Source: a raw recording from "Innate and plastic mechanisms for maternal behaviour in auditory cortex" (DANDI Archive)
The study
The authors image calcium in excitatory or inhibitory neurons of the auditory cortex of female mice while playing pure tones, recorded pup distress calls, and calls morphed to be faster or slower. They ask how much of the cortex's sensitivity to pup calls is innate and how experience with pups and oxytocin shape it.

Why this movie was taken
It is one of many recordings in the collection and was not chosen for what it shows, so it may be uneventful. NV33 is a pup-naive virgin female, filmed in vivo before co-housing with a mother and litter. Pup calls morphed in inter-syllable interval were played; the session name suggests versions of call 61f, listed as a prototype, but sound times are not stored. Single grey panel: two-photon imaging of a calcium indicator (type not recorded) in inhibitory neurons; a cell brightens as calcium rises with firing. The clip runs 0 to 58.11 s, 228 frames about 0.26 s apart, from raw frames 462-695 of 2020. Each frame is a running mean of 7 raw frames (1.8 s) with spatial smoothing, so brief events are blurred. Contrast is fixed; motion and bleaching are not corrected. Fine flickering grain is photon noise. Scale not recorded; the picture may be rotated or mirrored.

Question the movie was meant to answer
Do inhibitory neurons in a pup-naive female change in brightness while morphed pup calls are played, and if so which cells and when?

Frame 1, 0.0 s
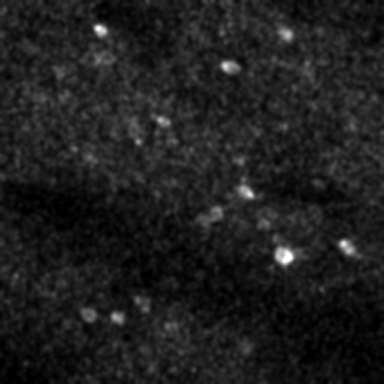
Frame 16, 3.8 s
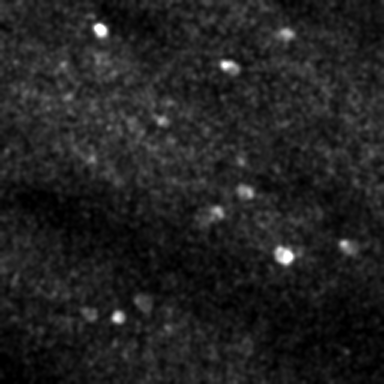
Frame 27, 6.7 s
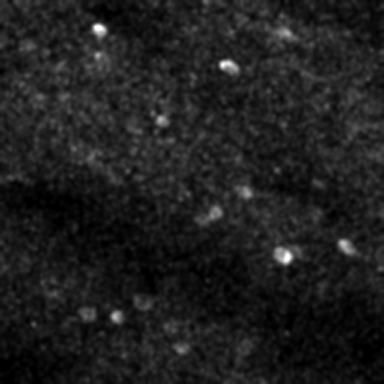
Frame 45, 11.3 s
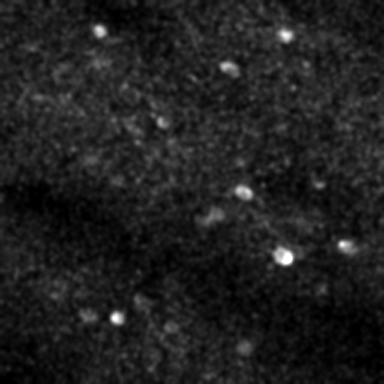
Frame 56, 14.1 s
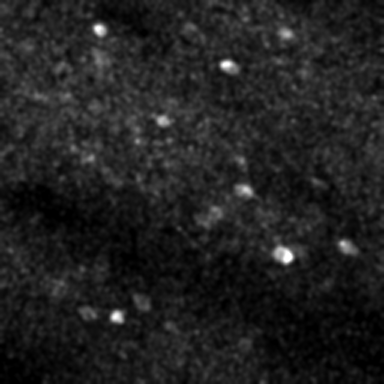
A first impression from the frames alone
Three separated somata tend to dim near the neuropil crests and recover between them, as if the rhythm were inverted in cell bodies. Seen in the sampled frames: the cell above the ringed cell is bright near 0-1.5, 9.7-11.5, 21-23, 29.7-31.5 and 43 s, and dim near 4.9-6.7, 15-18, 24.8, 34.8-36 and 45.8 s. The elongated cell is bright near 8-11.5, 19.7, 29.7 and 40.4-44.8 s, and dim near 4.9, 16, 24.8, 34.8-38 and 45.8 s. The upper-right cell is compact and bright near 11.3, 23.3 and 43 s, and dim, narrow or blurred near 4.9-6.7, 14.1, 26.4, 36.1 and 45.8 s. The haze crests at about 4.6, 14.8, 25.4, 34.8 and 45.6 s. The notes treat these dips one at a time and never as a recurring phase. Inference: a repeated sound may suppress these interneurons, for example through inhibition from other interneurons, while their surroundings receive excitation. Call-suppressed inhibitory cells would matter for the naive state. The main rival is a depth shift repeating with the rhythm, because the upper-right cell also changes outline.

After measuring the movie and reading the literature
Three interneurons' "inverted rhythm" does not hold up
Three inhibitory neurons in a mouse's hearing cortex tend to fade just after five chosen peaks of the surrounding glow in this one-minute clip, but they are not out of step with the glow, the fading is no more than chance once the choice of cells and timing is allowed for, and it does not repeat in two other recordings of the same cells.

The first reader proposed that three interneurons in a pup-naive female dim when the surrounding haze crests and recover between crests. If true, inhibitory cells would be suppressed while their surroundings are excited. The tests that would settle this, alignment to sounds and the full unsmoothed recording, cannot be run.

The fluctuations are clear in two of three cells; in the upper-right cell the named bright and dim values nearly touch. The haze recurs with a strongest period near 10 s.

The phase claim fails as stated. None of the three cells is anti-correlated with the haze at zero lag, and only one dips at the crests. What remains is a later trough, 0.5-2.5 s after the reader's five crests, in three of three cells and five of five crests. It survives dropping any single crest and correction for the choice of trio (p 0.005), but not for trio and window together (p 0.146), nor other ways of defining the crests (p 0.16-0.92). Two further cells of 14 do the same. In every cell and crest the trace was already higher 1-3 s before the crest, so ordinary decay is not separated from suppression.

The trough is absent in two of two other recordings of the same cells. One of them does show zero-lag inversion in two of the three cells, which counts against a flat dismissal. In the six movies 0-3 of 20 automatically found spots are anti-correlated with haze and 7-14 of 20 positively.

A focus shift may contribute. Background texture far from the cells predicts their sum in held-out halves, and difference images between sister movies track the sum in four of six projections. Against it, two projections show nothing, the upper-right cell is unrelated in all six, the trough shrinks but persists after regression (-1.12 to -0.67), the cell outlines hardly change, and the proxy can mix with activity. That these texture changes are depth is an inference.

The excerpt holds few crests, and the 1.8 s running mean leaves few independent samples, so selection could have produced the alignment. Axial motion is known to give opposite-signed changes in interneuron imaging (PMC7318612, opened). The source paper could not be opened. I conclude that there is no inverted rhythm: slow cell fluctuations, shared mainly by two cells and perhaps partly optical, fell after five chosen crests. Suppression of the cell above the ring is not excluded, but is unlikely.

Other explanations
1. Focus shift repeating with the haze as the main cause: evidence above; covers at most 2 of 3 cells, 4 of 6 projections. About 15%.
2. Suppression of these interneurons by sound or network: for, 5 of 5 late dips in this clip, AR residual dip, zero-lag inversion of 2 of 3 cells in rec_15980892; against, positive zero-lag correlation here, 0 of 2 repeats of the late dip, p 0.146 corrected; untested, sound timing. About 10%.
3. Ordinary decay after excitation that starts with or before the haze: best lags UR -0.5, EL -1.3, AR -2.8 s, i.e. cells lead; in 15 of 15 cell-crest pairs the value 1-3 s before the crest exceeds the late value. Compatible with the main explanation; not separated from suppression by these data.
4. Neuropil over-subtraction: not the sole cause; raw traces dip too (UR -0.76, EL -0.89, AR -1.15).
5. Lateral motion: shift SD about 0.3 px, registered; but UR correlates -0.48 with the vertical shift, so some of UR may be residual motion.
6. Processing: the centred 1.8 s running mean and 1.3 px blur cannot by themselves invert a signal or shift it later, but they widen events, raise autocorrelation and leave few independent samples. The excerpt is 234 of 2020 raw frames with 5-7 crests, which could well have produced this alignment by selection. Fixed display saturation affects mainly the brightest somata, not these dips.

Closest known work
PMC7318612 (opened, passages read) is the nearest: axial shifts of a few microns dim one structure while another brightens, and z-correction changes the apparent sign of correlations of VIP-interneuron synapses with running. Same: opposite-signed changes between structures in interneuron imaging. Differs: V1, boutons rather than somata, a measured reference volume and vessel marker, running rather than a haze rhythm. Nothing established here is new beyond it.
PMC13321355 (opened): cites Schiavo et al. 2020 for rebalanced excitation and inhibition; c-Fos across the brain, no interneuron traces.
PMC4460767 (opened for suppression terms, no match): VIP responses in V1 and A1.
PMC5519560 (not opened, abstract only): neuropil calcium coherent over long distances and more reliable than nearby somata.
PMC3403242 (not opened, abstract opening only): pup-call-evoked inhibition in auditory cortex, plastic as calls gain salience.

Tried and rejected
Zero-lag inversion (correlations positive, 0 of 3). Neuropil over-subtraction as sole cause. Haze gain as the reason background texture predicts the cells (prediction survives its removal). Focus as the sole cause (UR unrelated, 2 of 6 projections null, dip persists after regression). My first label 'artefact' (withdrawn: the depth evidence is too mixed). Not runnable: alignment to sounds, z-stack or calcium-insensitive marker, the other 1,786 raw frames, unsmoothed frames.

